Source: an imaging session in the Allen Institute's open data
# Inhibitory neurons of visual cortex ignore the moment a mouse quits its task, but change when it comes to rest

The mouse in this session gave up in two steps. After 27 minutes it all but stopped licking for rewards, but kept running on and off. Ten minutes later it stopped running too. The images went on as before for the rest of the hour, so the session separates two things that usually go together: doing a task and being physically active.

The 634 inhibitory neurons recorded in its primary visual cortex hardly registered the first step. After the second, their calcium signal sank to nearly half. Their main response to a picture now came after it had gone, and they lost their response to a missing picture. Then, a quarter of an hour later and with the mouse still in place, part of the earlier behaviour of the circuit came back. These cells seem to follow an internal state that accompanies running but does not require it.

## The circuit and the experiment

Inhibitory neurons set how strongly and for how long the cortex responds to its input. From other work, they fall into a few families. Parvalbumin cells pool local excitation and return fast inhibition. Somatostatin cells inhibit the dendrites of excitatory neurons. VIP cells mainly inhibit other inhibitory cells, and Lamp5 cells supply slow inhibition near the surface. Here all inhibitory families were targeted together with the calcium indicator jGCaMP8s, so any family name given below is an inference.

The cells lay at seven depths from 102 to 390 micrometres, in a column about 400 micrometres wide, and each was sampled about 9.5 times a second. The mouse, a seven-month-old male, stood head-fixed on a running disc. One of eight natural images, the standard training set, flashed for a quarter of a second every three quarters of a second. Licking 0.15 to 0.75 seconds after the image changed earned water. About 4% of flashes were omitted. Grey screen came before and after the task, and a short film ended the session.

In the first 27 minutes, called working below, the mouse ran at about 30 cm/s and licked in time to 83 of 129 changes, typically after 0.48 seconds. It licked to about 6% of ordinary repeats. Afterwards it answered only 2 of 185 changes.

Slow changes are given as a percentage of the working level, meaning the brightness of cell bodies above their surroundings while the mouse ran and worked. Fast responses are given in SD, the standard deviation of each cell's own signal over the session. They include some glow from surrounding processes, and removing all of it cuts flash responses by half or more. Both measure calcium, which follows firing only indirectly. A ± value is the standard error across trials.

## 1. The network sinks for minutes and partly recovers in seconds

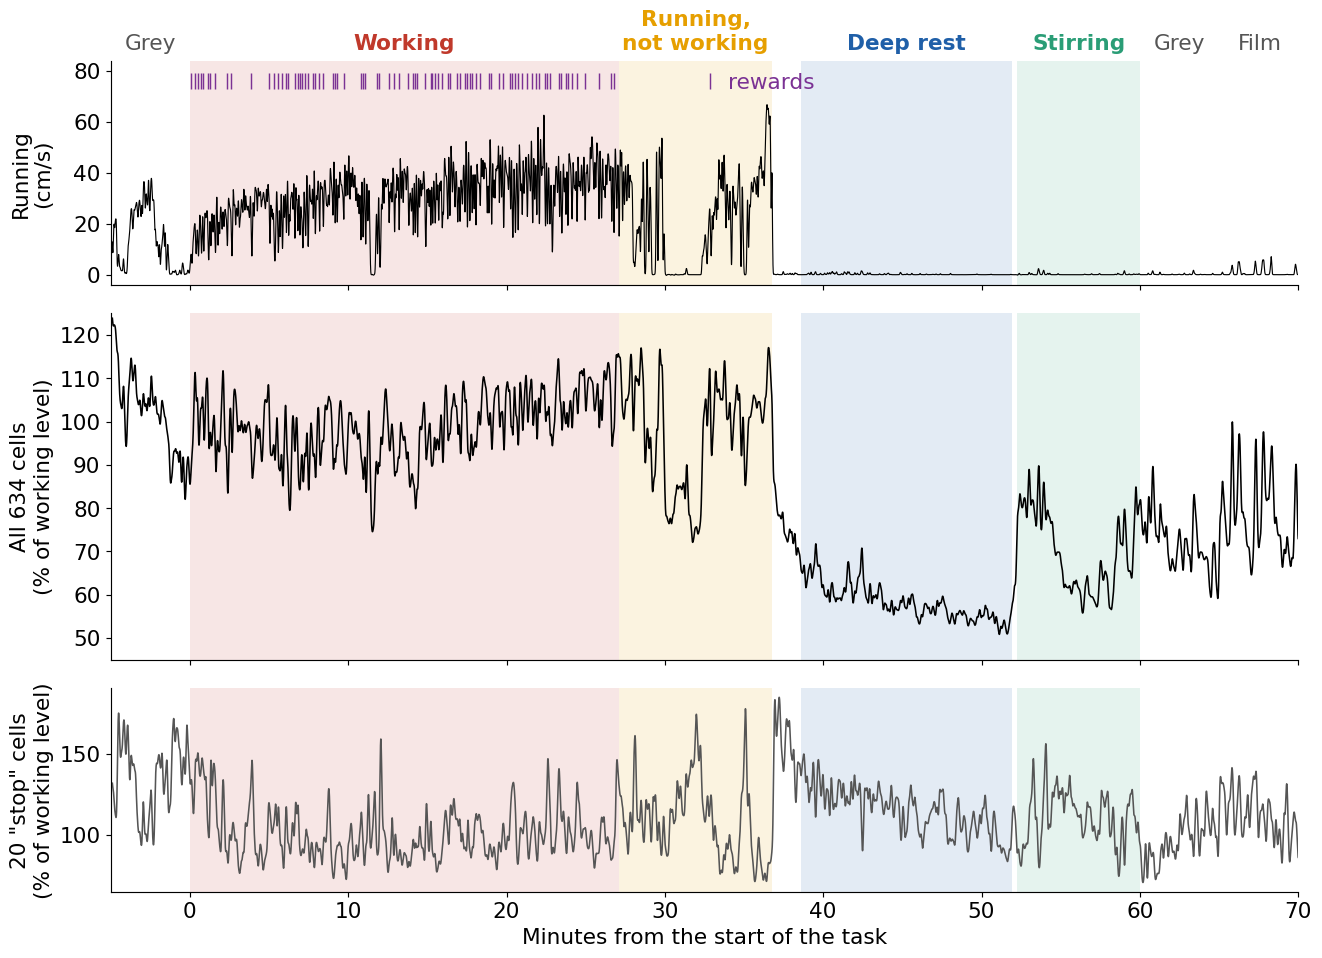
Quitting the task did not lower inhibitory activity. When the mouse ran without working, the population averaged 106% of its working level, the same as in the last five minutes of work. When running ended for good, at minute 37, activity fell from 110% to 85% within several seconds. It then kept sliding, with a time constant of about three minutes, and reached 53%.

I call the 13 minutes at the bottom of this slide deep rest. Activity averaged 58%, with 87% of the cells dimmer than they had been at work and 27% having lost more than half their signal. Every depth took part.

At minute 52 the population jumped from 53% to 81% in under half a minute, and 94% of cells brightened. The disc jiggled but averaged under 1 cm/s. The cells that gained most tended to be those that running had favoured earlier (rank correlation 0.57). Activity then waxed and waned around 70% until the task ended, a period I call stirring. Bleaching cannot explain such a reversal, and the focus drifted by less than 5 micrometres over the session.

Small movements meant different things in the two still periods. In deep rest, 36 twitches of the disc were followed by almost no change in the network (0.6 ± 0.6 percentage points). During stirring, 24 twitches that were no larger came with a rise of 5.2 ± 0.9 points. The rise began about when the disc first moved, or slightly before. The network may therefore have shared a cause with the movement.

The likely cause is arousal. In other mice, noradrenergic axons in cortex track quick pupil dilations, while cholinergic axons stay active through longer ones, including those of running (Reimer and colleagues, Nature Communications, 2016). A slow withdrawal of these signals, followed by an abrupt return, would fit. This remains a guess, because no pupil measurement was available. Deep rest is defined by the cells' own activity, and it could include drowsiness or sleep.

## 2. A few cells switch on when running stops

About two thirds of the cells rose and fell with running speed. A minority did the opposite. Twenty cells passed the strictest test, brightening as the mouse slowed even with no correction for the glow of the surrounding tissue. Looser criteria gave up to 92.

These 20 were identified before the final stop, which then provided an independent test. All of them brightened, by a median factor of 1.7, while the typical remaining cell fell to 0.74 of its previous level. Seventeen lay at 102 or 146 micrometres, probably because the glow is weakest there; once it was removed, weaker examples were at least as common in the deepest planes. As the bottom trace of the first figure shows, the 20 peaked soon after the stop and then faded with everything else, back to about their working level.

They thus behave like cells released from inhibition by their running-driven neighbours, while still depending on the same slow background drive. Molecularly identified inhibitory types with opposite preferences for running and stillness are known to coexist in this area, even within one family (Bugeon and colleagues, Nature, 2022). That study also found several types most active in the least aroused state. Here few cells gained in deep rest, perhaps because this rest was unusually long.

## 3. In stillness, cells share their fast fluctuations

When the mouse was still, fluctuations faster than a few seconds became more widely shared. Apart from their average response to the images, pairs of cells at different depths had a moment-to-moment correlation of 0.008 during steady running and 0.028 in deep rest. Single-cell noise keeps these values small. Averaged over many cells, the upper and lower parts of the column correlated at 0.56 during running and 0.78 in deep rest. Removing the surrounding glow more aggressively shrank the pairwise values but left a more than twofold difference. With swings of up to a minute included, the two states differed little.

This is the expected signature of a cortex moving from continuous activity to brief shared surges and lulls, in which inhibitory cells are recruited together by local excitation. It did not need deep rest. The pairwise correlation was already 0.024 in the first minutes after the mouse stopped, and was still 0.022 during stirring.

## 4. In deep rest, the main response comes after the image has gone

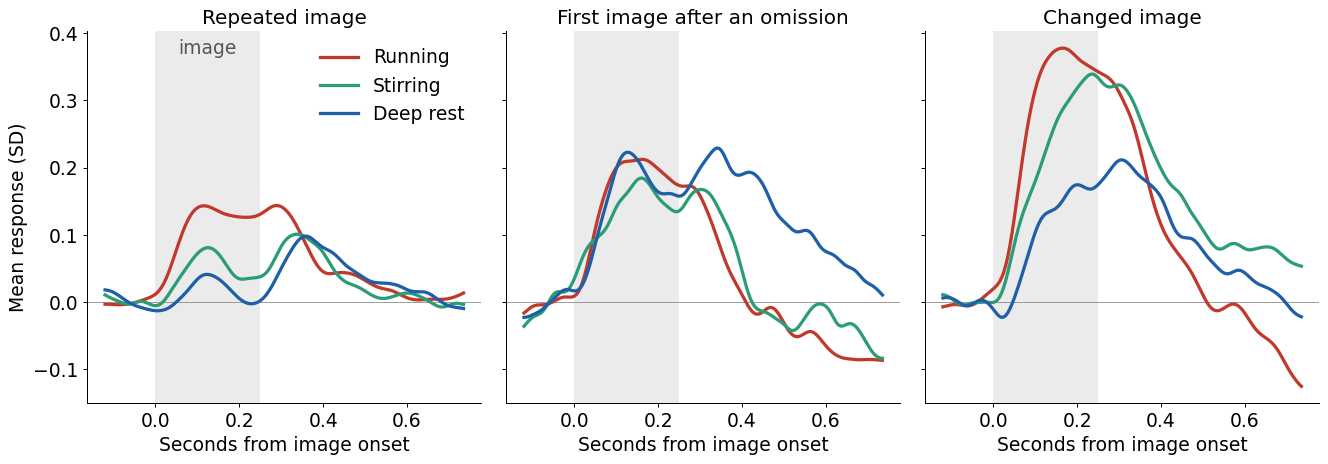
During running, 82% of the cells responded to a repeated image, or 42% with all surrounding glow removed. The population reached half its initial peak about 50 milliseconds after onset, stayed up through the flash, gave a small second peak as the image vanished, and dropped quickly.

In deep rest this plateau split into two separate peaks. The onset response shrank from 0.14 to 0.03 SD, and activity returned to baseline while the image was still on the screen. The main peak now came at 0.36 seconds, about 110 milliseconds after the image had gone. Activity in this late window was 0.09 SD, against 0.08 during running. The late response exceeded the onset response in 80% of cells in deep rest, compared with 20% during running. Stirring gave an intermediate shape.

Two cautions limit the size of the effect. With the strictest removal of surrounding glow, those fractions become 67% and 41%. Also, the resting onset response rides on the falling tail of the previous flash. Measured against trials with no flash, it shrinks by about 40% instead of 75%.

The circuit had not simply lost its visual input. After an omission, which lengthened the grey interval from 0.5 to 1.25 seconds, the onset response in deep rest was 0.19 SD. That matches the 0.20 SD seen after omissions during running, and is hard to reconcile with shut eyes. The resting circuit could still respond strongly, but needed longer between images to do so.

A plausible mechanism is slower recovery between flashes in the pathway from thalamus to cortex. The late peak could be a true response to the image disappearing. It could also be a rebound, since familiar stimuli are known to evoke oscillations near 5 Hz in this area (Gao and colleagues, Journal of Neuroscience, 2021). It was at least twice as large for two of the images as for the other six, so it depends on what was shown. This session cannot choose between the two explanations.

## 5. The response to a missing image needs an active network, but no task

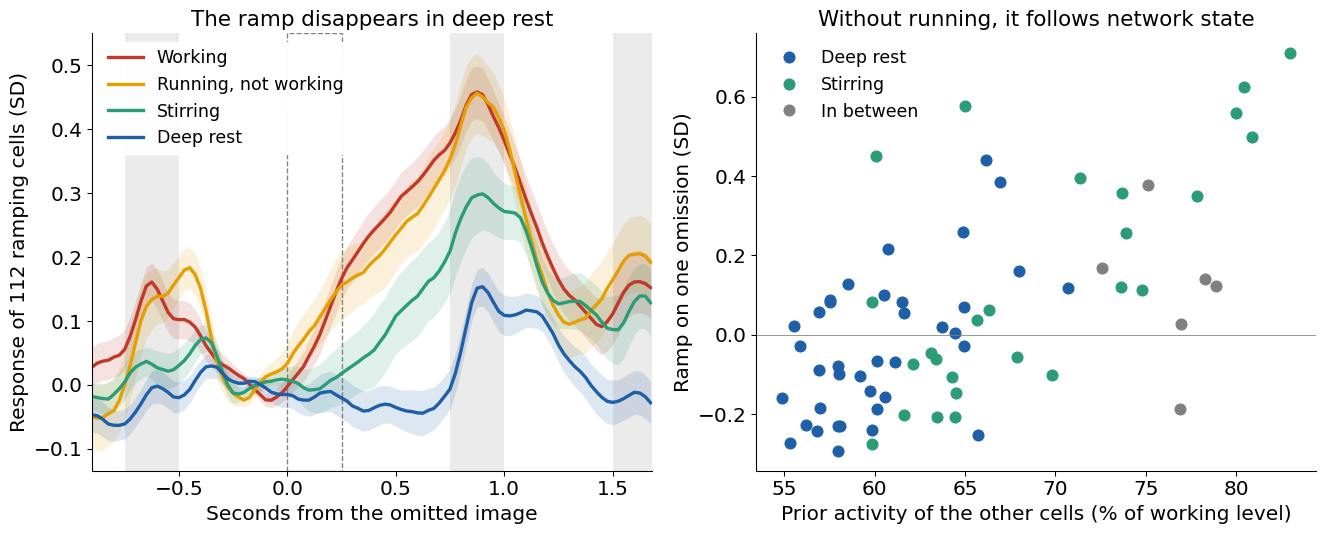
When a flash was omitted during running, 178 cells (28%) climbed through the empty interval, and 38 declined. Ordinary flashes treated as mock omissions yielded at most one climbing cell. Ramping cells made up 35% of those above 200 micrometres and 22% of those below. Such ramps are well known in VIP cells viewing familiar images (Garrett and colleagues, eLife, 2020), and the bias towards the surface suits that family.

What this session adds is the condition under which the ramp appears. A group of 112 cells, picked on half of the working omissions, rose by 0.32 ± 0.04 SD on the other half. When the mouse ran without working, they rose by 0.28 ± 0.06 SD. In deep rest the ramp was gone, at −0.03 ± 0.03 SD, and no individual cell showed a reliable one. During stirring it returned to 0.14 ± 0.06 SD.

Across the 70 omissions after running had ended, the ramp was larger when the rest of the network had been more active in the preceding seconds (rank correlation 0.59). The relation held on the 56 omissions with no detectable movement of the disc (0.54). Neither running nor working for water was necessary.

The end of the task resembled one very long omission. The same cells peaked about 1.7 seconds after the last image appeared, and subsided within about ten seconds. This happened only once, and spontaneous surges of similar size occurred soon after. Across cells, though, larger ramps also went with a preference for plain grey over flashing images (rank correlations of 0.46 and 0.26 at the start and end of the task).

The simplest account is that arousal supplies these cells with a steady drive, and each image holds that drive in check, after the brief rise seen at its onset. High-contrast stimuli are known to suppress VIP cells (Millman and colleagues, eLife, 2020). If an image is skipped, the cells climb; if the drive is absent, there is nothing to release. This account needs no prediction of the next flash, although the data do not exclude one.

## 6. The change signal is the same whether or not the mouse licks

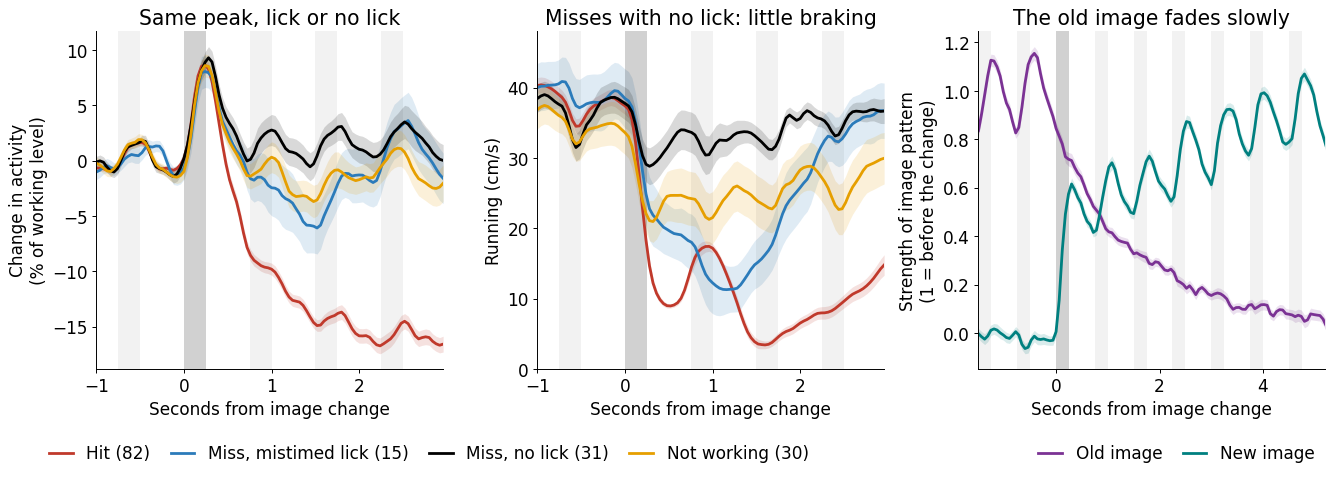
During running, a changed image evoked more than twice the response of the preceding repeat, which was about 0.13 SD. The response was 0.34 SD on 82 hits, 0.32 SD on 46 misses, and 0.35 SD on 30 changes after the mouse had quit. The pattern across cells did not predict a lick better than chance, either just before the change or in its first 0.2 seconds. Flashes that preceded mistaken licks evoked ordinary responses.

Misses were of two kinds. On 15 the mouse did lick, nearly always too late, and braked from 38 to 16 cm/s. On the other 31 it slowed only from 37 to 32 cm/s. Twenty of these involved two difficult images, which drew timely licks only 18% and 24% of the time, against 64–88% for the others. On those 20 the mouse kept its speed and gave no sign of noticing, yet the cells responded in full, at 0.34 SD. After quitting, it still braked from 34 to 24 cm/s at changes, so it probably saw many that it left unanswered.

Hits diverged from misses as the mouse stopped to drink. Population activity then fell by 16 percentage points. The usual relation between speed and activity accounts for about 10 of them, and the remainder could reflect drinking or reward.

Unlike the omission ramp, the change signal survived deep rest. The whole response fell to 0.14 SD, but repeats now evoked almost nothing, so a new image still added about 0.15 SD, compared with 0.21 SD during running. This suggests that the two kinds of surprise have different sources. The change signal probably arises because a new image uses synapses that repetition has not tired, a mechanism that accounts well for excitatory responses and errors in this task (Hu and colleagues, PLoS Computational Biology, 2021). The inhibitory cells would inherit that signal, and the decision to lick would be made elsewhere.

## 7. Broadly tuned cells carry a precise and lingering trace of the image

The typical responsive cell rose for all eight images. Its sparseness was 0.28, on a scale where 0 means equal responses to all images and 1 means a response to only one. Fewer than 1% of responsive cells exceeded 0.7. Yet 90% of all cells held reliably different levels for different images. Together they identified the image on 98% of held-out repeats during running and 69% in deep rest, where chance is 12.5%. This precision lay in levels built up over repeats. The rise caused by one flash gave only 40% during running, and chance in deep rest.

This pattern outlasted the picture. During running it still identified the image 94% of the time late in the grey interval, and 60% of the time at the end of an omission. After a change, the old pattern faded with a time constant of 1.5 to 2 seconds, while the new one built up over five or six flashes, as the right panel of the last figure shows. During the first flash of a new image, the pattern pointed to the old image on 73% of trials and to the new one on only 21%.

It is tempting to see this as the memory that the task requires, but two results argue for caution. The trace faded at the same rate whether or not the mouse licked. It was also much shorter in the surrounding mesh of fine processes, where identification fell from 71% during a flash to 19% by the end of an omission. Thin processes clear calcium faster than cell bodies. The likeliest explanation is that the cell bodies retain calcium from earlier flashes, and showing that they keep firing would take electrical recording.

## What the session suggests

This is one column in one mouse, and each state came in a fixed order, so state is partly entangled with time and thirst. The partial recovery near the end is the best evidence that state is what matters.

Within those limits, the inhibitory population carried two kinds of signal. Image identity and image change persisted, weakened, through every state. The background level of activity, the sustained response during an image and the ramp during a missing one seemed to depend on a slow internal variable. The background level moved about as far while the mouse sat still as it did between running and stopping.

